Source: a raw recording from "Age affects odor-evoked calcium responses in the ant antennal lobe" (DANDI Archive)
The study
The authors image odour-evoked calcium in the antennal lobe of living clonal raider ants (Ooceraea biroi), about two weeks old (nurse-like) or two months old (forager-like), given five general odorants, two alarm pheromones or paraffin oil solvent, and ask whether odour coding differs with age.

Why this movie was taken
It is one of many trials, not chosen for what it shows and possibly uneventful. A 60-day-old worker (ant5, 10 January 2023) gets 48% ethanol, a general odorant, triggered from 2.4 to 7.4 s. GCaMP6s in Orco-positive olfactory sensory neurons reports calcium in their axons in the glomeruli. Right antennal lobe, two-photon; up is lateral, right anterior, though the picture may be rotated or mirrored. Top row: mean of 4 planes 25-70 µm deep; bottom: 4 planes 85-130 µm deep; glomeruli outside these are missed. Left: fluorescence, contrast set per row. Right: dF/F against the first 3 volumes (dark grey no change, brighter a rise, black a fall). 40 volumes, 1.21 s apart, 0-47.18 s; 0.385 µm per pixel. Aligned in x and y only: depth shifts can cause flicker or mottling, and bleaching slow dimming.

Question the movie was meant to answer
Does calcium in the glomeruli change around the ethanol stimulus in this older ant, and if so where, when and in which direction?

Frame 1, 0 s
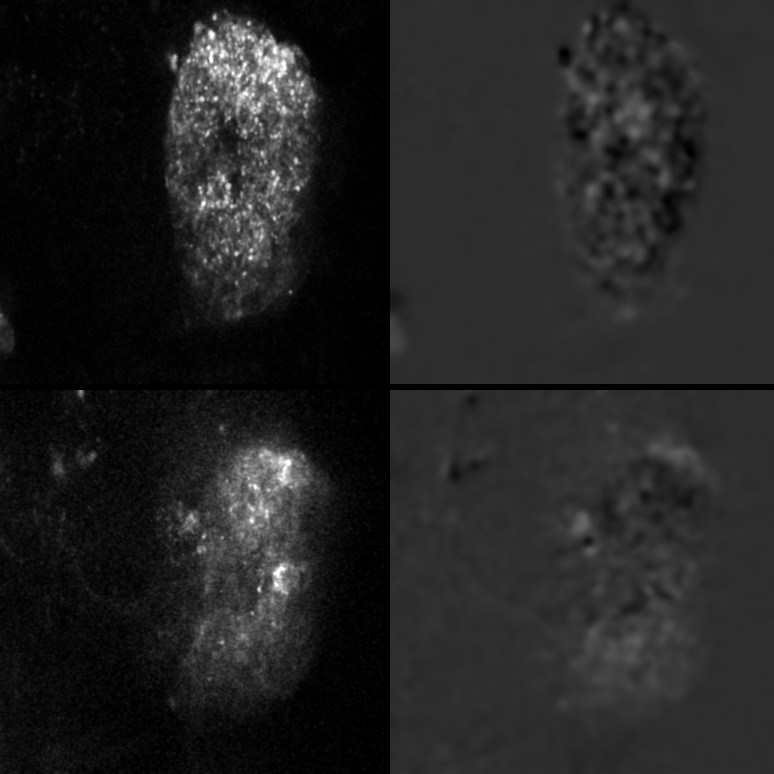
The antennal lobe is the ant's first olfactory relay: each olfactory sensory neuron in the antenna usually expresses one odorant receptor together with the co-receptor Orco, and neurons sharing a receptor send their axons to the same glomerulus, where they synapse onto projection neurons and local interneurons. When an odorant opens the receptor-Orco channels, spikes travel to the axon terminals and calcium enters, so GCaMP6s here reports sensory input rather than the lobe's output. Clonal raider ants have about 500 glomeruli, and earlier work found that general odorants activate sparse subsets of them. The trial asks which terminals, if any, respond to ethanol in a forager-aged worker.

Ethanol has not yet been triggered, so the axons are at rest. Labelled terminals pack the superficial lobe, their puncta probably varicosities holding indicator at resting calcium; deeper neuropil is dimmer, with a few bright glomerulus-sized patches. That brightness reflects indicator density and depth as well as calcium, so it does not show activity. Because this volume belongs to its own baseline, the fine mix of rises and falls most likely reflects slight tissue movement. The faint, diffuse rise at one end of the deep lobe, probably medial, could be a depth shift or spontaneous activity, and it cannot be an ethanol response.

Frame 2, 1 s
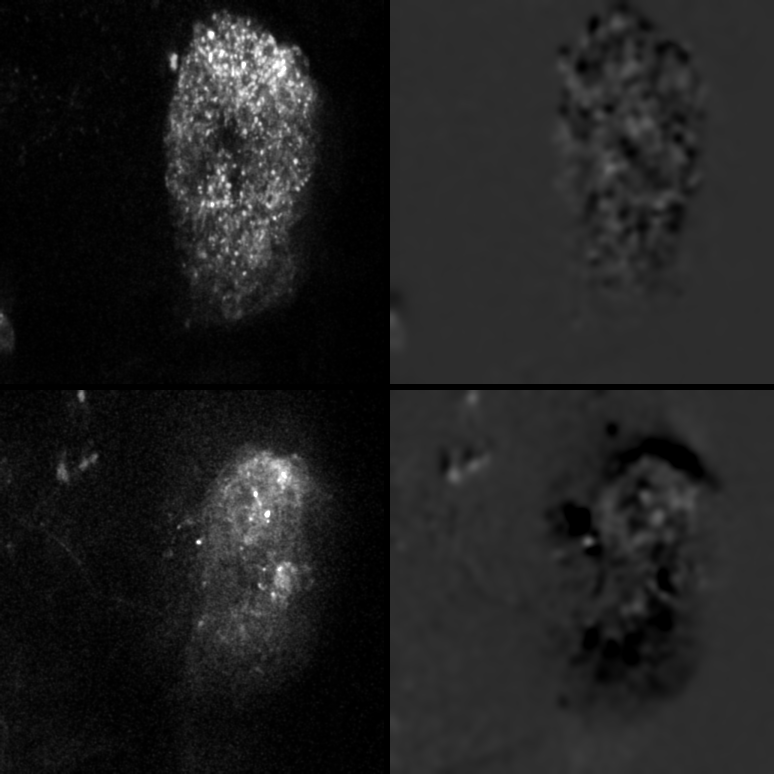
The deep antennal lobe has most likely moved in depth, with its sensory axons still at rest, because ethanol has not yet been triggered. Within one volume the deep lobe's outline shrinks at its lateral end, leaving a crescent of lost signal. The glomerulus-like patch beside the lobe nearly disappears, while small labelled structures farther away sharpen. Terminals losing calcium would dim in place without redrawing the lobe's edge, so different tissue has probably entered these planes. The ant's brain may have been pushed by muscle contraction, gut movement or haemolymph pumping, though none of these is visible here.

The medial neuropil that was faintly raised at 0 s is now below baseline, which favours the depth-shift reading over spontaneous activity. Superficial terminals keep their layout, with only fine mottling. This volume is also part of the baseline, so a later rise in the crescent or the side patch could simply be tissue returning.

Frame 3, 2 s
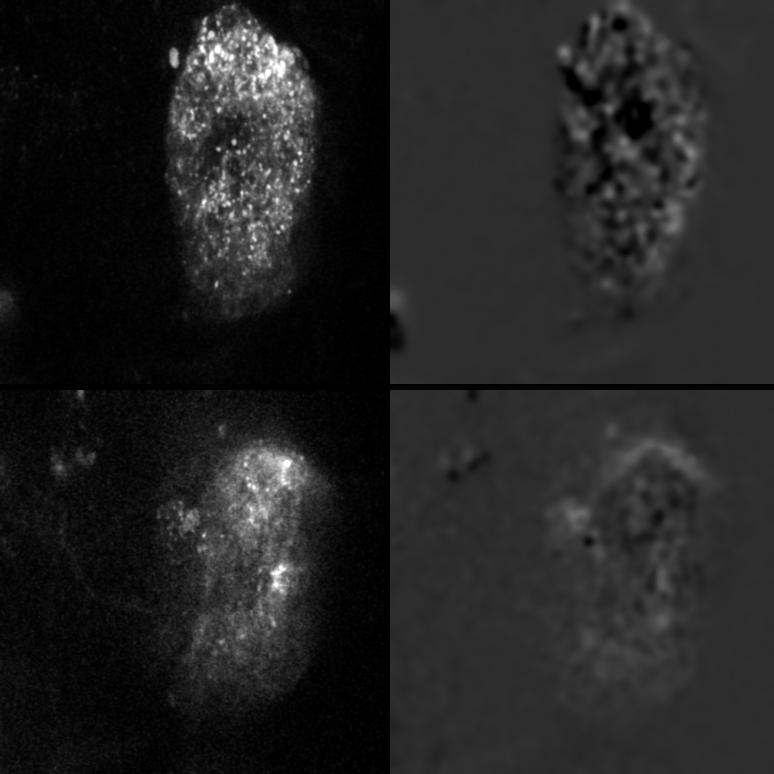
The push on the lobe has left the deep planes but now shows in the superficial ones, and nothing yet looks like sensory axons answering ethanol. Deep neuropil refills the lateral crescent, the glomerulus-like patch beside the lobe reappears, and the small structures farther away blur again. This joint reversal supports the note at 1 s: those terminals had left the imaged planes rather than lost calcium. Their dF/F rises are partly built in, because the dip at 1 s lowered their baseline.

Superficial terminals, which kept their layout at 1 s, are now the displaced ones. Puncta rearrange across the lobe, a dark gap widens in its lateral half, and rises run along the probable anterior edge. One short push could do both if the planes are scanned downward and it straddled the two volumes, but that is a guess. Because this volume is also in the baseline, the gap's baseline is now too low and the anterior edge's too high.

A compact cluster of terminals inside the deep lobe is brighter, but its dF/F rise is weak and no larger than the movement effects. The trigger falls at about this volume, though vapour probably needs time to reach the antenna, and a very early response would be partly hidden.

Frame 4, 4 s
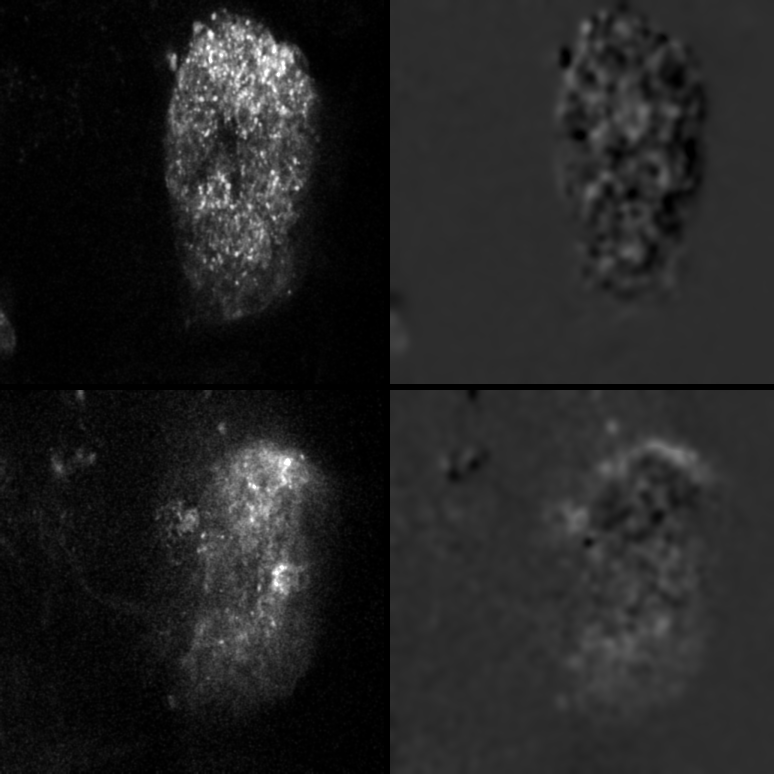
About a second into the ethanol trigger, and in the first volume outside the baseline, no glomerulus stands out as responding. Sensory axons with the matching receptor should brighten together as a glomerulus-sized patch that holds its place. Instead, superficial terminals have settled back into their layout at 0 s: the dark gap has filled in, and a labelled structure beyond the lobe has moved medially to where it was before the push. The remaining mix of small rises and falls mostly comes from the baseline, which includes the displaced volume at 2 s. The slight rise over the former gap and the fall along the anterior edge are no larger than they were at 0 s.

The deep lobe keeps its recovered outline. The lateral crescent and side patch remain above baseline, as expected from the dip at 1 s. The compact bright cluster looks more ring-like but shows no clear dF/F rise, which weakens the hint at 2 s.

Deep medial neuropil is slightly and diffusely raised, by about 10%, the same as before the trigger. The lowered baseline at 1 s explains that better than ethanol does. A response should grow or persist in the coming volumes.

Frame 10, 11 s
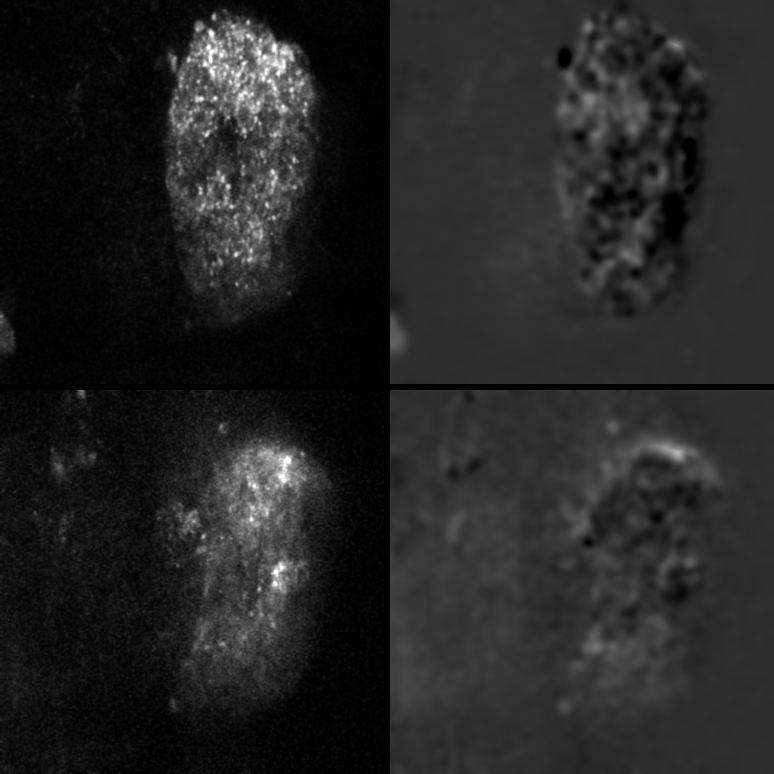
Sensory axons in the lateral half of the superficial lobe, at its probable posterior margin, have most likely answered ethanol. A group of terminals about 12 µm across, plausibly one or two glomeruli, was flat at 4 s, rose to about 23% by 5 s, peaked near 35% at 8 s, just after the trigger ended, and has fallen to about 20% at 11 s. Neighbouring terminals rise more weakly. The puncta keep their layout as they brighten, as rising calcium would look. In a second ethanol trial from this ant the same place rose with nearly the same size and timing, whereas ethylpyrazine did not raise it during the trigger.

Terminals along the anterior edge have dimmed in both depth ranges, superficially by about 30% at 7 s compared with 0 s. Suppressed firing or presynaptic inhibition could do this, but the margin looks indented, its baseline was raised at 2 s, and the second trial shows no such early fall, so displacement or shadowing is likelier.

Faint haze has risen outside the lobe since 5 s. It could be stray light from active labelled tissue, or a change in depth or scatter. The lateral crescent has brightened beyond what its low baseline explains, probably through slow drift. Deep medial neuropil is still weakly raised without clear growth.

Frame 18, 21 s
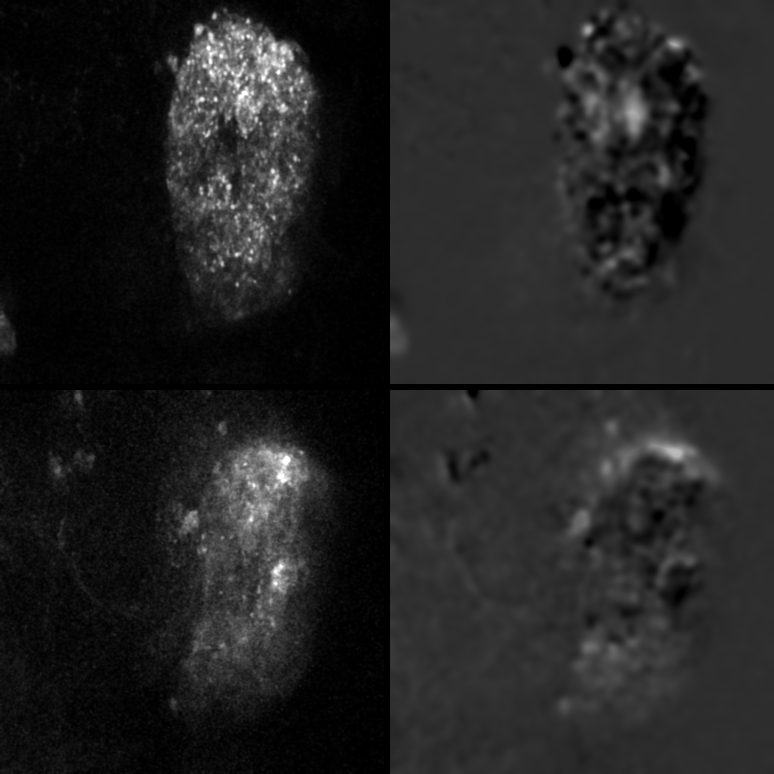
A second group of superficial axon terminals, in the lateral half of the lobe beside the dark gap, now looks calcium-rich, while the posterior cluster that rose with the trigger has faded to baseline. The new patch is glomerulus-sized, and its puncta brighten together. It stood at about 25% at 10-11 s, jumped to 45% at 12 s and has held near 55-65% from 13 to 21 s, unlike the shifting mottle around it. Terminals of neurons sharing one receptor would rise this way. But the jump came about five seconds after the trigger ended, and the second ethanol trial from this ant shows no rise there. Spontaneous firing, an off-response, lingering vapour or slow depth drift are all possible, so its link to ethanol is much weaker than that of the earlier cluster. Its baseline was also lowered by the gap at 2 s, which accounts for some of the rise.

Tissue has changed: a thin, curved fibre has appeared outside the deep lobe, the side patch has sharpened and the haze has mostly cleared. The superficial anterior margin stays dim long after the trigger, which favours displacement over brief inhibition. Deep medial neuropil remains weakly raised, without sustained growth.

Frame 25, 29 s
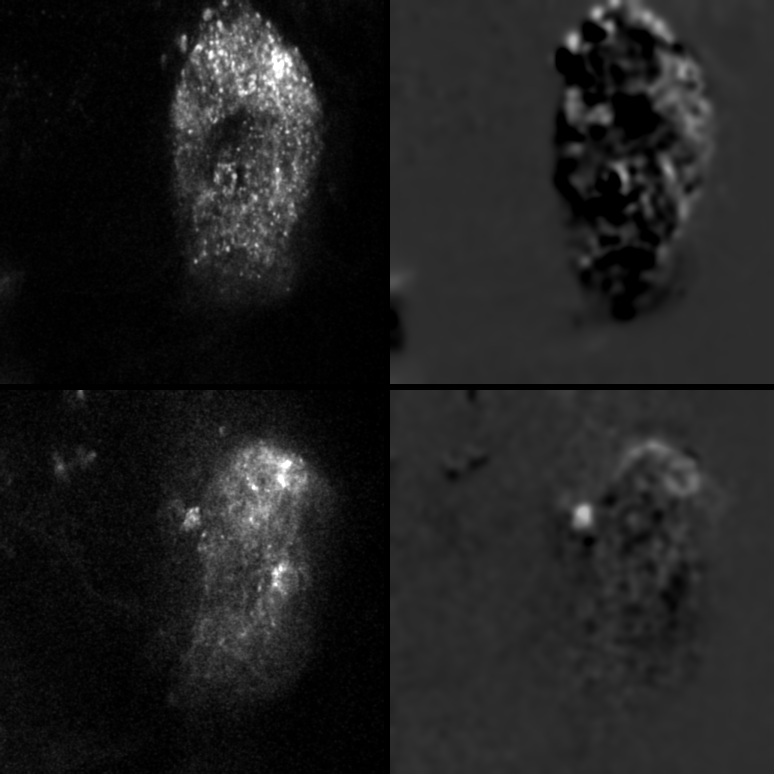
The antennal lobe is repeatedly moving in and out of the imaged depths, and no new calcium response to ethanol has emerged some 20 seconds after the trigger. The posterior cluster that answered early is near baseline whenever its layout returns. The superficial patch beside the dark gap is still raised by about 60% at 24 s, goes dark with the displacement at 25 s, returns at 27 s with the earlier arrangement of puncta, weakens at 28 s and is replaced by a wide dark gap at 29 s. Moving tissue explains these interruptions, because calcium would not switch the surrounding anatomy too. It does not by itself explain the steady brightness before them, so calcium or slow drift both remain open.

The superficial anterior margin is partly raised in the displaced volumes and dim again at 27 s, so its brightness follows position, which further weakens inhibition as the cause. Deep neuropil dips at 22 s, drops out at 25 and 28 s and refills in between, and its medial rise goes with these shifts, being nearly absent now.

The patch beside the deep lobe became compact and about 60% brighter than at 0 s from 23 s, and it is still so at 27 and 29 s, but it vanishes with each displacement. Added calcium there is possible, but unproven.

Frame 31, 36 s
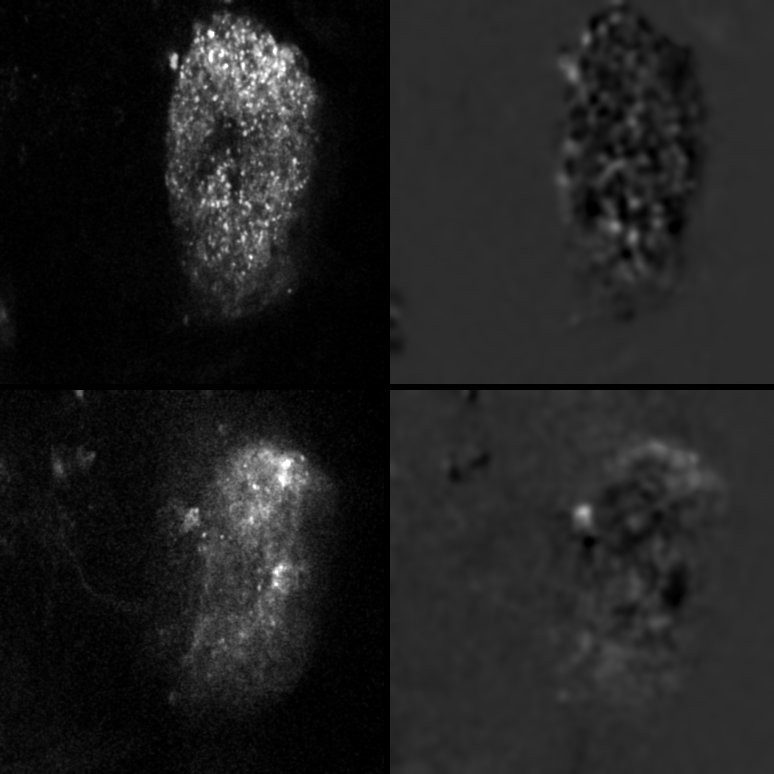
No ethanol response remains in the sensory axons almost 30 seconds after the trigger ended, and the lobe keeps being displaced and then settling back. At 31 s and again at 35 s the deep lobe loses its lateral crescent, side patch and much of its medial neuropil together, and within one volume all return. Calcium clearing from unrelated terminals would not remove and restore the tissue outline this way, so brief pushes on the brain are likelier, source unseen.

Superficial terminals have regained their layout since 29 s: the wide dark gap has narrowed and the anterior rise is gone, so that rise was probably displacement too. The patch beside the gap has faded, from about 23% at 30 s to 13% at 34 s and almost nothing at 36 s. Faint medial brightening in the deep lobe recurs at 34 and 36 s but not at 35 s, again following position.

The side patch stays raised whenever it is in view, without growing. It is still about 25-45% brighter than at 0 s, so its near-absence from one baseline volume accounts for only part of this. Slightly different tissue or added calcium must supply the rest. The compact deep cluster sits below baseline, possibly from a small lasting depth change or reduced calcium.

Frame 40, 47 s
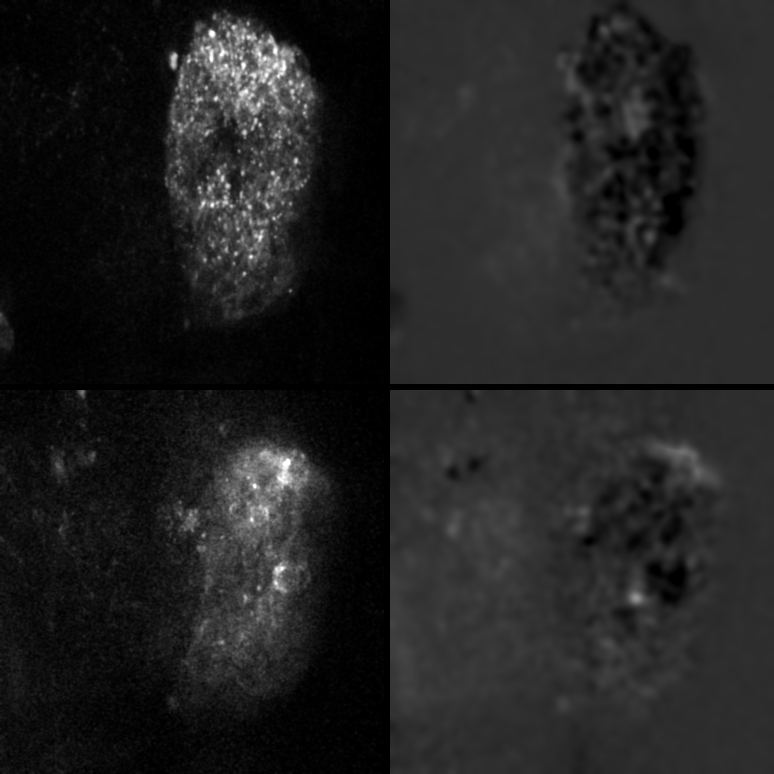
The sensory axons end the trial without any ethanol response still running, about 40 seconds after the trigger ended. The strongest displacements came late: at 39 s and again at 44 s signal drops across much of both depth ranges while the deep lobe's outline contracts. At 40 s the deep lobe has largely recovered while superficial terminals are still displaced, and after 44 s the layout is largely restored one volume later. These fast reversals again fit brief pushes on the brain.

The superficial patch beside the dark gap brightened again, to about 45% at 38 s and 40-45% at 41-42 s, with its layout intact. So long after ethanol, recurrence suggests spontaneous activity or depth wander more than an odour response. At 45-47 s it is only about 15% raised, no more than at 4 s, which its low baseline can explain.

The axons do not return exactly to baseline. Haze outside the lobe returns without odour and the curved fibre fades, so depth has probably drifted. The compact deep cluster stays low beside a small raised spot, a pairing that suggests shifted terminals. Widespread superficial dimming could be bleaching or drift.

The side patch, raised whenever visible until now, is only weakly raised and about as bright as at 0 s, so its low baseline alone cannot explain its earlier brightness; depth or calcium must also have changed.

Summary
Orco-positive sensory neurons carry odour signals from the antenna to receptor-specific glomeruli, and GCaMP6s reports calcium in their axon terminals. During the ethanol trigger (2.4-7.4 s), a group of superficial terminals about 12 µm across, in the lateral half at the probable posterior margin, brightened in place. It was flat at 4 s, rose by 5 s, peaked near 35% at 8 s and had faded by about 21 s, most likely a calcium response.

A second superficial patch, beside the dark gap, rose to about 45% at 12 s, held near 55-65% from 13 to 21 s and was last that bright at 24 s. It faded by 36 s and returned at 38 and 41-42 s. Terminals along the probable anterior margin had dimmed by 7 s, where displacement is likelier than inhibition.

Brief displacements, probably pushes on the brain, affected deep neuropil at 1, 25, 28, 31, 35, 39 and 44 s, with smaller dips at 22, 24 and 42 s, and superficial neuropil at 2, 25, 28-29, 31, 35, 39-40 and 44 s. The lobe largely recovered its layout each time. By 47 s many superficial terminals were dimmer, through bleaching, drift or reduced calcium.

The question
Yes, probably: calcium rises in one small superficial posterolateral group, perhaps one or two glomeruli, within about 1-2.5 s of the trigger. The strongest support is a second ethanol trial from this ant, in which the same place rose at 5 s and peaked near 36% at 7-8 s. Ethylpyrazine in this ant left it near baseline during the trigger, although it strongly activated a different, deep glomerulus. In two other older ants, ethanol also raised superficial terminals in the lateral half, clearly in one and only by about 10% in the other. No solvent trial was compared.

The later patch beside the gap is not a reliable ethanol response. It jumped about five seconds after the trigger ended, was absent from the repeat trial and recurred some 30 seconds later. The anterior fall is not reliable inhibition: its baseline was raised by movement, and the repeat did not show it during the trigger. No deep glomerulus gave a convincing response. Weak responses and unsampled glomeruli remain possible.

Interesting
1. The posterolateral terminals outlast the trigger, peaking as it ends and fading over some 12 s. Lingering vapour, slow indicator decay or calcium stores could stretch the response; in flies, a 5 s odour recruits stores in these axon terminals (PMC3226658). I am fairly confident of the response, not of the cause of its tail. Measured vapour timing, solvent trials and shorter pulses would test it.

2. The patch beside the gap stays up for about 12 s, then recurs. Its terminals could be firing spontaneously, or a brighter glomerulus could be drifting into the planes. Confidence that it is calcium is low to moderate. A calcium-insensitive marker and odour-free recordings would test it.

3. Displacements are nearly absent from about 4 to 21 s, then recur. Superficial planes shift one volume after the deep ones at 1-2 s, and stay displaced after the deep ones recover at 29 and 40 s, so a push may straddle two volumes if planes are scanned downward. In the repeat trial, too, the strong displacements came only after about 30 s, so the quiet may belong to time in the trial rather than to odour. Filming muscles and gut during odour and solvent trials would test it.

4. Some terminals form rings, superficially at 29 s and in the deep cluster at 47 s. In honeybees, labelled axons from hair-like sensilla arborise mainly in the outer regions of glomeruli (PMC4148592), so these may be glomerular shells cut across. Confidence is moderate. Fine depth stacks with a synaptic counterstain would test it.

